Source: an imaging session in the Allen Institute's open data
# In a resting mouse, visual cortex pauses and then rebounds after a stimulus has gone

When this mouse sat still, a brief pattern of moving stripes added little or nothing to the total activity of its visual cortex. A minority of neurons fired and many others went quiet. A sharper event came afterwards. The stripes vanished, the cortex paused, and about 350 milliseconds after their disappearance a largely different set of neurons fired together in two visual areas.

In one part of the experiment this rebound landed on the moment the next stimulus was due, so it looked like a prediction. It behaved instead like a fixed delay in a resting, probably drowsy circuit, and it disappeared when the mouse ran. The session was designed to find signals of violated expectation. In this animal, behavioural state changed the cortex far more than surprise did.

## The circuit and the experiment

Primary visual cortex (V1) receives signals from the eye through the thalamus. It passes them to the neighbouring lateromedial area (LM), which projects back. In the textbook scheme, thalamic input arrives mainly in layer 4, spreads to layers 2 and 3 above, and leaves for subcortical targets from layer 5 below. Layer 1, at the surface, holds a thin scattering of inhibitory neurons.

The mouse was a three-month-old male whose neurons, excitatory and inhibitory alike, made a fast calcium indicator concentrated in the cell body (jGCaMP8s). A two-photon microscope followed 707 neurons in V1 and 722 in LM for 74 minutes, about 9.5 times a second. Each area was sampled at four depths: about 65, 170–200, 300 and 400 µm. These probably correspond to layer 1, layer 2/3, the top of layer 4 and the top of layer 5. "Activity" below means firing inferred from calcium.

The mouse had no task and stood, head fixed, on a disc it could turn. It ran for 35% of the session and was still for 52%, including spells of several minutes with a narrow pupil.

The stimuli were mostly drifting stripes, called gratings. The session opened with gratings in 14 directions at a regular rhythm. A fixed sequence then repeated for 28 minutes, with occasional violations, and the opening block was shown again. Later came an unbroken random stream of gratings, one grating repeated at irregular intervals, a grating with prerecorded motion, a film of shifting patterns, and small patches for mapping the visual field. The records do not say whether the mouse had met the sequence before.

## A pause, then a rebound

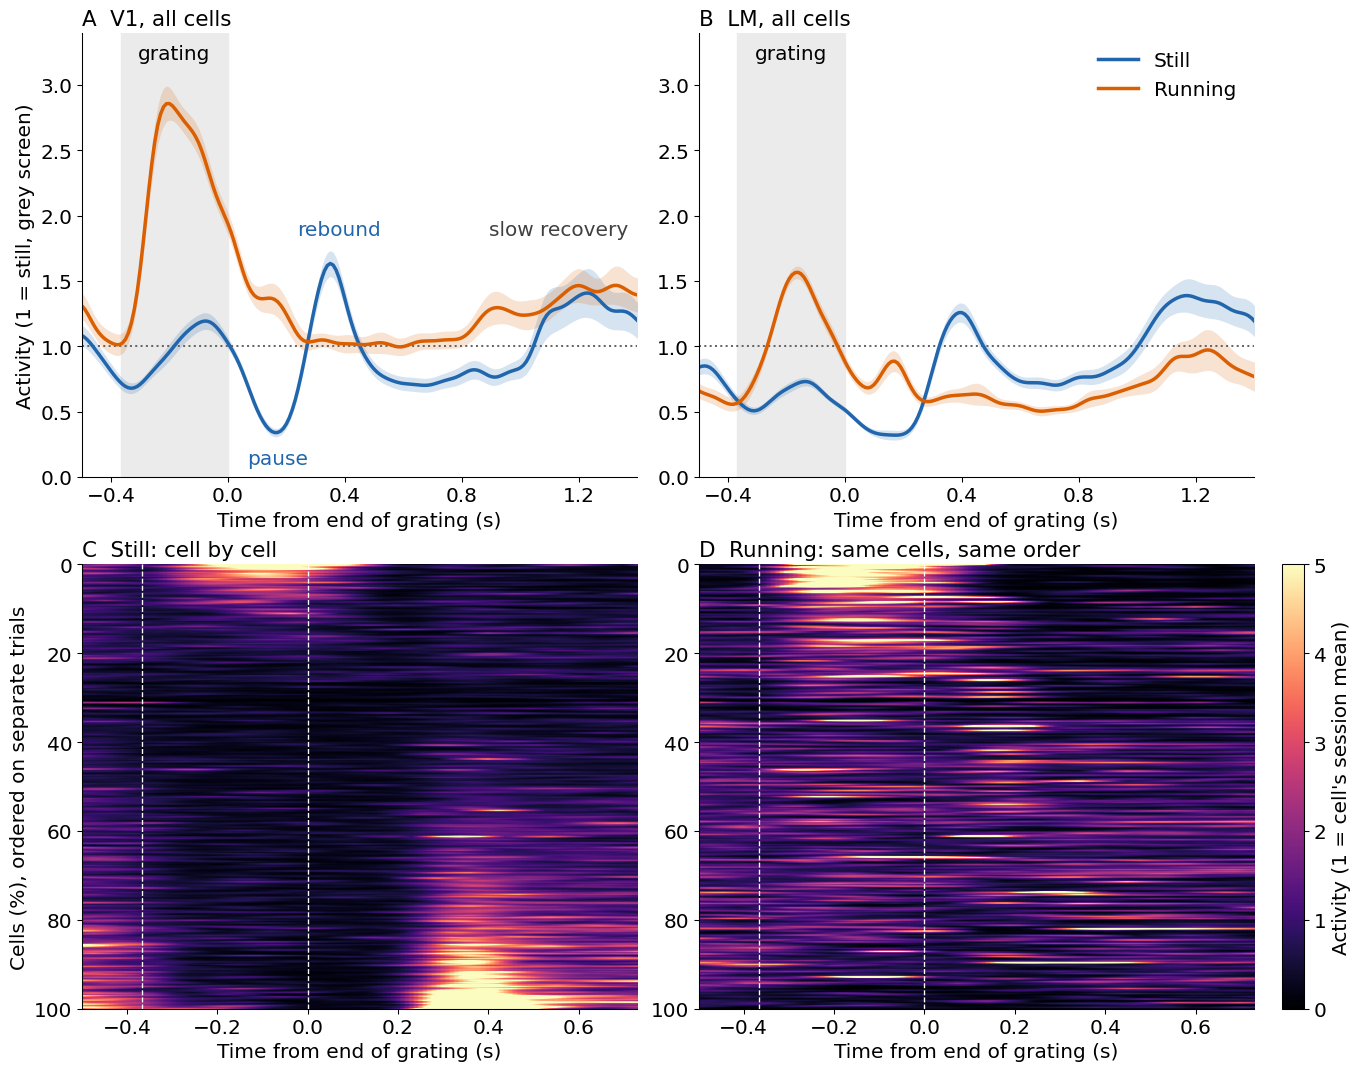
**1. At rest, the end of a grating quietened the population and then briefly released it.** The irregular block shows this best, because long grey intervals followed many of its 367 ms gratings (panels A and B; shading is standard error). The reference is the grey screen from 0.7 s after a grating onwards. With the mouse still, V1 was no more active during the grating, at 1.02 times that level. LM fell to 0.61. Some cells responded strongly, but nearly half dropped below half their grey-screen activity.

About 170 ms after the grating ended, activity across both areas sank to about a third of the grey-screen level. It then surged, peaking at about 350 ms. During this rebound the population was 1.6 times as active as during the grating, and 72% of cells fired more. V1 reached 1.38 times the grey-screen level and LM 1.13.

Activity then sagged again and recovered only after about a second, when it roughly matched the rebound. Against that late level the rebound stood at 1.2 in V1 and 0.95 in LM, neither clearly different from 1. It was therefore largely a brief escape from a suppression that long outlasted the grating.

Running reversed the picture. The grating now raised activity to 1.55 times the running mouse's grey-screen level, and neither the deep pause nor the rebound followed. The same contrast between states appeared in both regular blocks, half an hour apart. There, with gratings in 14 directions, the resting rebound only about equalled activity during the grating, at 1.15 and 0.87 times.

The likely mechanism is a wave of inhibition, or a sudden loss of thalamic drive, from which many neurons recover together. Other studies describe visually evoked 3–5 Hz oscillations in mouse V1 (Einstein and colleagues, 2017) and tie such rhythms to the loop between thalamus and cortex (Nestvogel and McCormick, 2022). The pause and rebound could be one cycle of that rhythm. This is a guess, since neither the thalamus nor membrane voltage was recorded.

**2. The rebound recruited its own cells and did not replay the stimulus.** A distinct peak after the pause appeared in 302 neurons, 21% of the total, against fewer than ten with the opposite pattern. These rebound cells lay at every depth and were commonest in V1 at 300 µm, where they made up 31%. The typical one was held to about 0.6 of its grey-screen activity by the grating and then jumped to three times that level.

The cells driven by the grating and the cells that rebounded were largely different (panel C, with running in D). Across neurons, the rebound pattern barely resembled the grating response, with a correlation of 0.09. It was much closer to the pattern of spontaneous activity on a grey screen, at 0.55. Most rebound cells did have a preferred grating direction, but it hardly predicted which gratings they rebounded after.

The rebound varied greatly from trial to trial and sometimes failed altogether. V1 and LM succeeded or failed together, with a correlation of about 0.8. V1 peaked about 30 ms earlier in the irregular block and 5–20 ms earlier in the regular ones. The swing was about 3.5 times larger in the rebound cells' bodies than in the surrounding tissue, so background glow does not explain it.

The end of a stimulus therefore seems to synchronise neurons that the resting cortex already tends to activate by itself. The event may start in V1 or its thalamic partner, but a lead of a fraction of one imaging frame is weak evidence.

## A delay that imitates a prediction

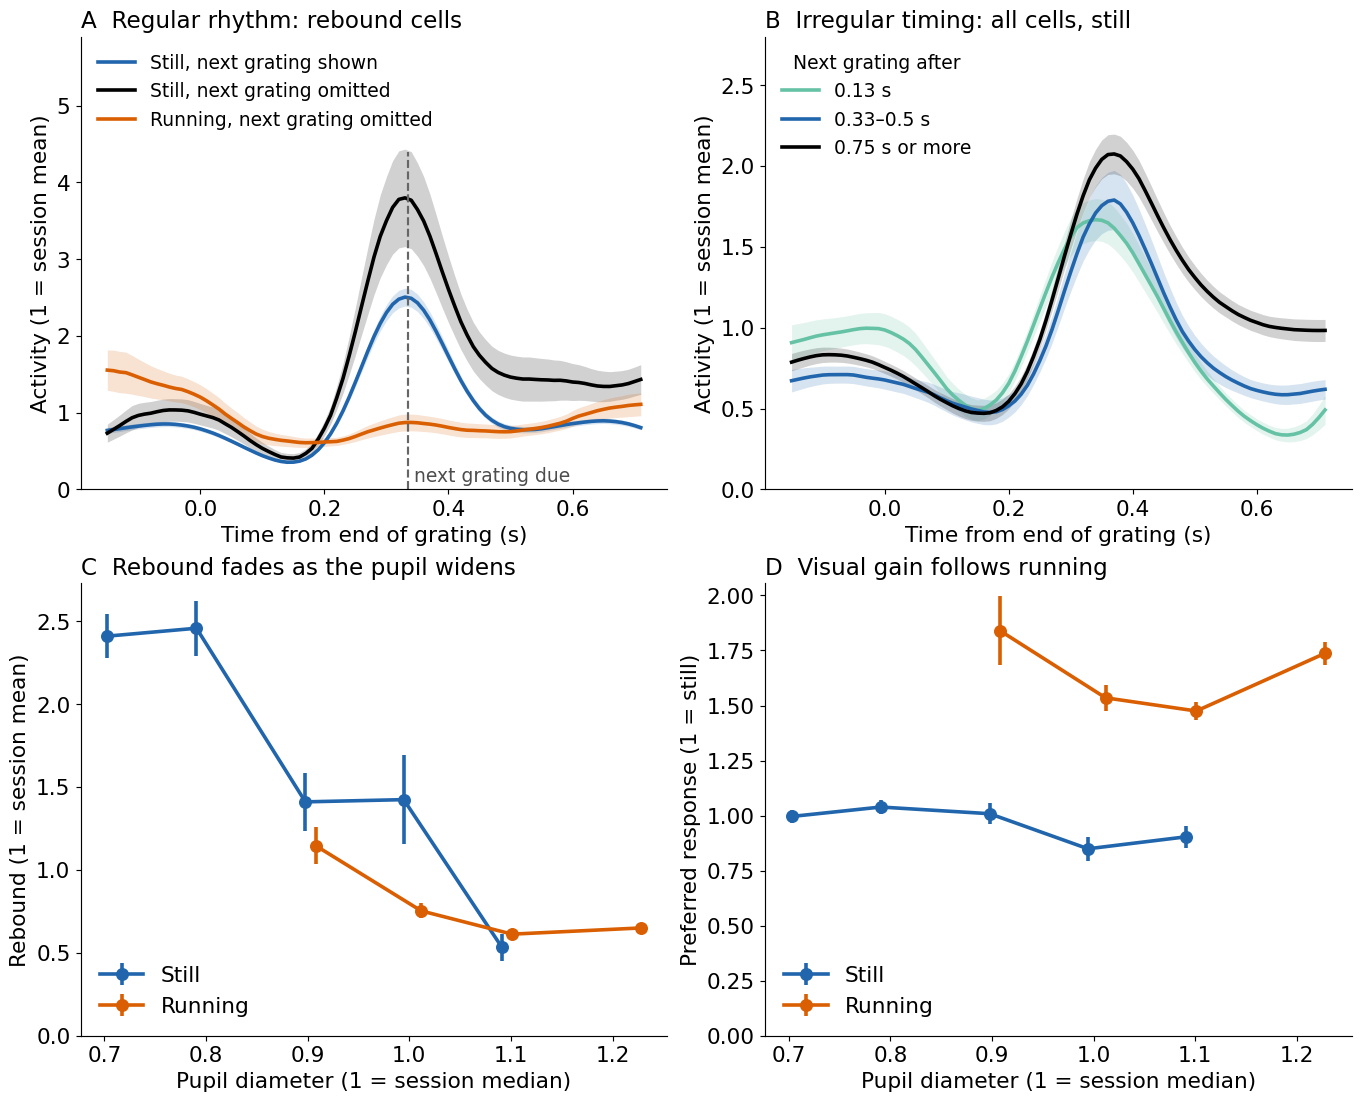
**3. The rebound arrived when the next grating was due, but it needed no rhythm.** In the regular blocks, each grating followed the last after a gap of 334 ms. Rebound cells peaked at 330 ms, too early to be responding to the new grating. When that grating was omitted they peaked at the same moment and about 1.5 times as high (panel A). Taken alone, this looks like a cortex that expects a stimulus and signals its absence.

But the excess on those 32 omission trials was present before the grating was due, when nothing was yet missing, so it is probably chance. The other blocks also argue against expectation. With unpredictable gaps, the population peaked at 340–370 ms whether the next grating came after 130 ms or after more than 750 ms (panel B). In the random stream, gratings followed each other with no gap to learn. An occasional blank there still drew a peak from the rebound cells 330 ms later. The clock thus starts when the stripes disappear.

The irregular block came after the regular ones, so a lingering learned interval cannot be fully excluded. The rebound was also much weaker after blanks within the fixed sequence. There the resting pupil was wider, and the blank followed a 45° grating, which gave some of the smallest rebounds in the regular blocks too.

**4. The rebound followed the pupil, while the strength of visual responses followed running.** Running and a wide pupil usually go together, but this mouse separated them often enough for a comparison. In the regular blocks, with the mouse still and its pupil narrow, rebound cells reached 2.4 times their session average. With the mouse still and its pupil wider, often just after a run, they reached 1.3. During running they stayed at 0.7 (panel C). In the sequence, the rebound was half as large with a wider pupil, even more than five seconds after a run. Within the irregular block the resting pupil was almost always narrow, and its small changes predicted nothing.

Responses to a cell's preferred grating behaved differently. At rest they were unrelated to pupil size, with a correlation of 0.01. Running raised them about 1.6-fold, and the difference remained at matched pupil sizes (panel D).

A large rebound did not detectably disturb the grating that arrived on top of it. Preferred responses after the largest third of rebounds were within a few per cent of those after the smallest third.

Two partly separate controls probably act on this circuit. Arousal weakens the tendency to pause and fire in unison, and something tied to locomotion amplifies visual input. The first would fit the known coupling between pupil dynamics and burst firing in the visual thalamus (Crombie and colleagues, 2024). However, Einstein and colleagues found their oscillation about equally often at high and low arousal, so it may not be the event seen here.

## Running, depth and stability

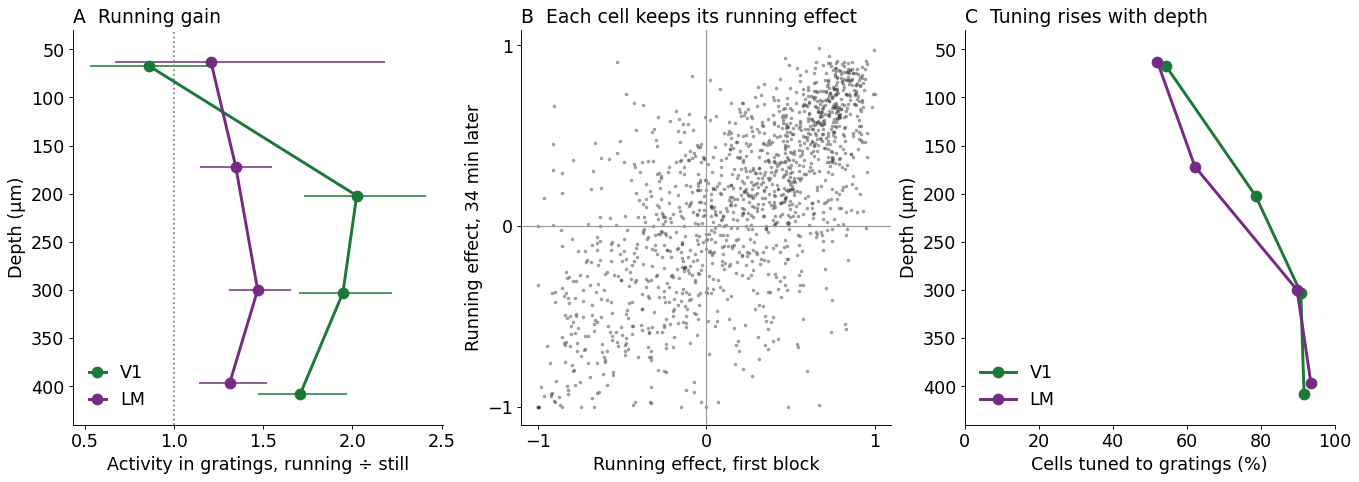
**5. Running doubled grating activity in V1, did less in LM, and pushed individual cells in both directions.** In the regular blocks, running multiplied V1's activity during gratings by 2.0, 1.9 and 1.7 at successive depths below the surface layer. In LM the factors were 1.3, 1.5 and 1.3 (panel A; bars are 95% intervals across cells). The 94 cells near the surface showed no clear net gain, at 0.9 in V1 and 1.2 in LM.

The gain depended on the stimulus. The same surface cells gained 2.5-fold during the sequence and 1.9-fold during the film. Deeper V1 gained 2.6-fold and 1.4-fold, each time more than deeper LM.

In the regular blocks, 49% of neurons were reliably more active when running and 18% reliably less, where chance would give 2.5% each. The effect was a fairly stable trait of each cell. Panel B scores it from −1, active only at rest, to +1, active only when running. Scores from blocks 34 minutes apart correlated at 0.69, or 0.5 among cells showing the least sign of brain movement. Scores for gratings and the film correlated at 0.49. Running mostly left preferences alone. Of 842 cells tuned in both states, 84% kept their preferred orientation to within 22.5°.

Other work shows that locomotion acts on several classes of inhibitory neuron, with effects that depend on the stimulus (Pakan and colleagues, 2016; Dipoppa and colleagues, 2018). A fixed mix of such inputs onto each cell could explain why some neurons consistently gain and others lose. This patch of LM evidently did not inherit V1's amplification in full.

**6. Almost every detected neuron responded to something, and the exceptions lay mostly in the upper layers.** At 300 µm and below, 90–94% of cells distinguished among grating directions. At 170–200 µm the share was 79% in V1 and 62% in LM, and near the surface it was 53% (panel C). Lacking grating tuning did not mean lacking vision: about half of the untuned cells responded repeatably to the film.

Only 2–3% of neurons showed no reliable response to gratings, their timing, the sequence, the patches or the film. They included a fifth of the 94 surface cells, 3–4% of the 478 cells at 170–200 µm and under 1% of the 857 deeper cells.

A similar rise in responsiveness towards layer 4 has been reported in V1 (O'Herron and colleagues, 2020), and here it extends to LM. Closeness to the input layer may be one cause, but the surface cells are probably of different types, and detectability also contributes. The unresponsive cells had much weaker signals, with peaks about 4 times the noise against 11 for the rest. Among cells of similar signal quality the depth gradient shrank. Neurons that never fired may have been missed altogether.

**7. Preferences survived half an hour of repetitive stimulation.** Of 902 cells tuned in the opening block, 83% preferred the same orientation, to within 22.5°, after the long sequence. Chance would give 38%. The population's responses in the opening block were enough to identify which of 14 directions was shown on virtually every later trial.

Some change did occur. Tuning curves agreed slightly less across the half hour than within a block, with correlations of 0.67 against 0.74–0.85, though the mouse also ran less in the later block. Resting responses grew by about half for directions absent from the sequence and by about a third for those in it. That hints at adaptation to the repeated directions, but the difference vanished during running.

Within the sequence itself, responses were no smaller in the last quarter than in the first. Preferences are probably set by wiring that a half hour of passive viewing hardly alters, while state adjusts how strongly they are expressed.

## Breaking the sequence

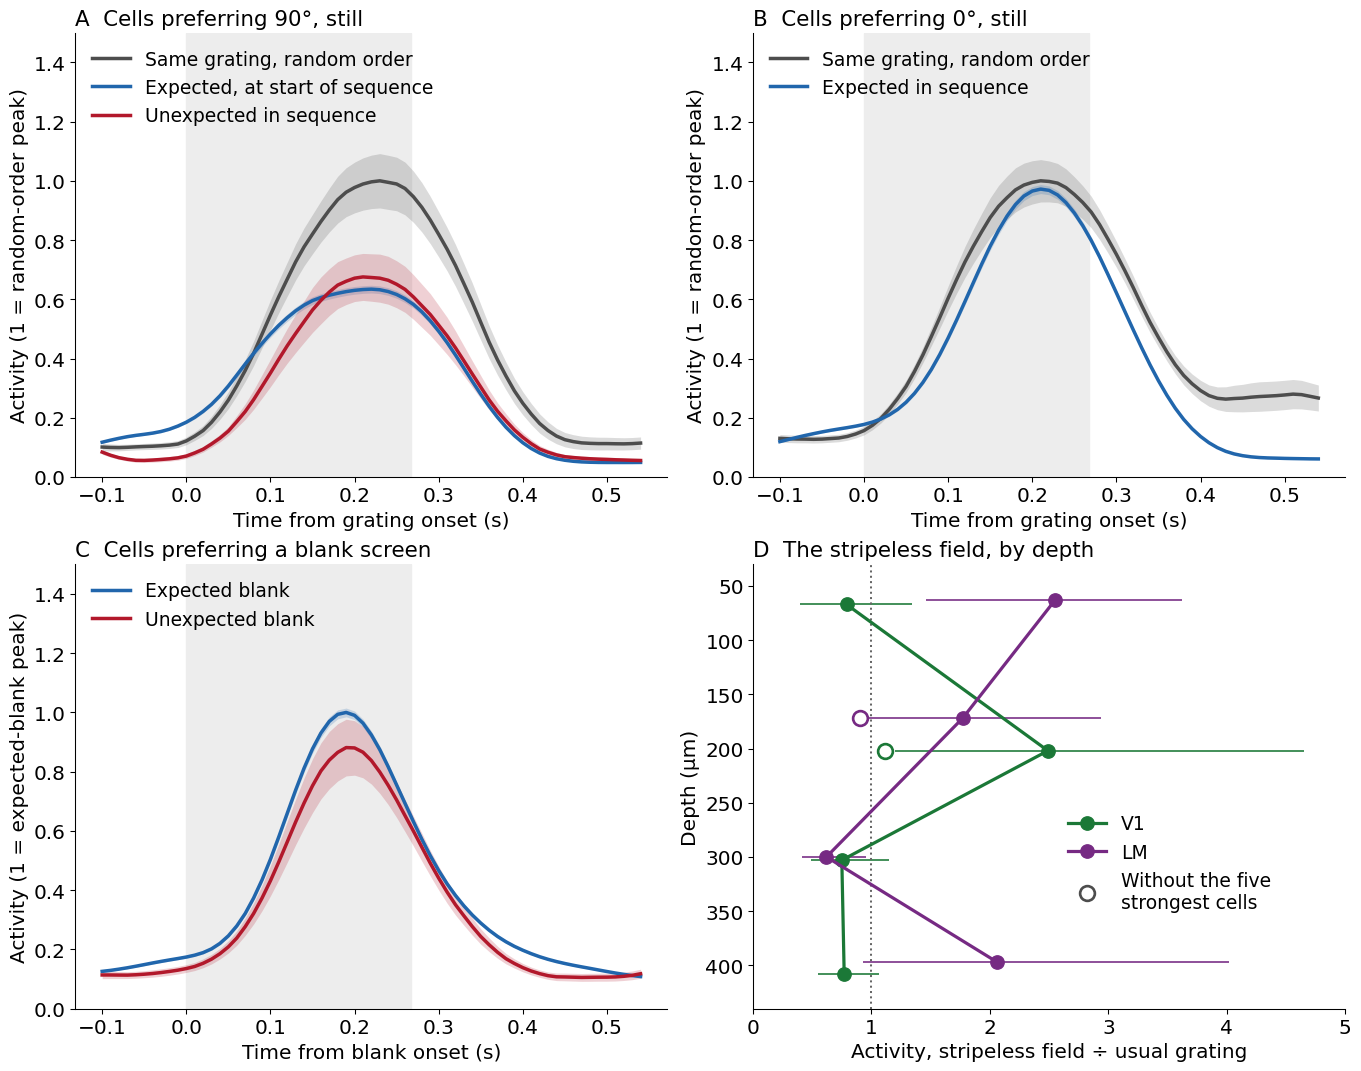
**8. Violations changed which cells fired, without a detectable population response to surprise.** The sequence ran 90°, 45°, 0°, 45°, blank, with each item lasting 267 ms, and it repeated 1,248 times. In 140 repeats the third item was replaced. There were 35 each of a 90° grating, a further 45° grating, a blank and a field logged as having no stripes. Total activity during these four was 1.0, 0.8, 0.6 and 1.1 times the usual.

The unexpected 90° grating drove 278 cells more than the usual 0° grating did. But 87% of them also favoured 90° over 0° in the random stream, where there was no order to violate. At rest, cells preferring 90° answered the surprise no more strongly than the expected 90° that opened each sequence (panel A; ratio 0.97, 95% interval 0.77–1.24). The surprise drew only 0.69 of their random-stream response, while cells preferring the expected 0° gave 0.88 of theirs (panel B).

Adaptation probably contributes to the shortfall, because the 90° cells fired at the start of every repeat, half a second before any surprise. The fully predictable second 45° grating likewise drew only 0.65 of the response to the first. Adaptation of that size could hide a modest error signal.

Missing gratings told the same story. Cells that favoured a blank screen responded about 0.9 times as strongly to the unexpected blank as to the expected one (panel C). Cells tuned to the missing grating did not fill it in. They stayed at about a tenth of their usual response, as in the expected blank. About 5% of all neurons did prefer the unexpected blank and 9% the expected one, so a small error-signalling group remains possible.

The stripeless field drove layer 2/3 about 2.5 times as strongly as the usual grating in V1 and 1.8 times in LM. At 300 µm the ratios were only 0.8 and 0.6 (panel D). LM's surface and deepest cells also responded strongly. This resembles the superficial signal that theories of prediction error expect, but it rested on a handful of neurons. Without the five strongest cells in each area, the layer 2/3 ratios fell to 1.1 and 0.9. Nor did the response skip the input layer, where about one cell in six was excited, just as in layer 2/3. This stimulus, probably a change in whole-screen brightness, appeared nowhere else, so the cells may simply prefer brightness changes.

Other experiments have found enhanced responses to unexpected orientations (Tang and colleagues, 2023). After days of training, another found extra activity when a grating stayed on in place of the next, but not for substitutions (Knudstrup and colleagues, 2024, a preprint). Half an hour of exposure may be too little, and every grating used as a violation here was already part of the sequence.

## What this session adds

These results come from one mouse on one day, with one patch of each area and no labels for cell types. Within those limits, they show a cortex with stable preferences and two modes of operation. During running, its activity rises with the stimulus and falls when the stimulus ends. At rest, the tuned cells still report the stimulus, but many others are held down and then briefly released together a third of a second after it ends. When stimuli happen to be separated by that same interval, the release is easily mistaken for expectation.

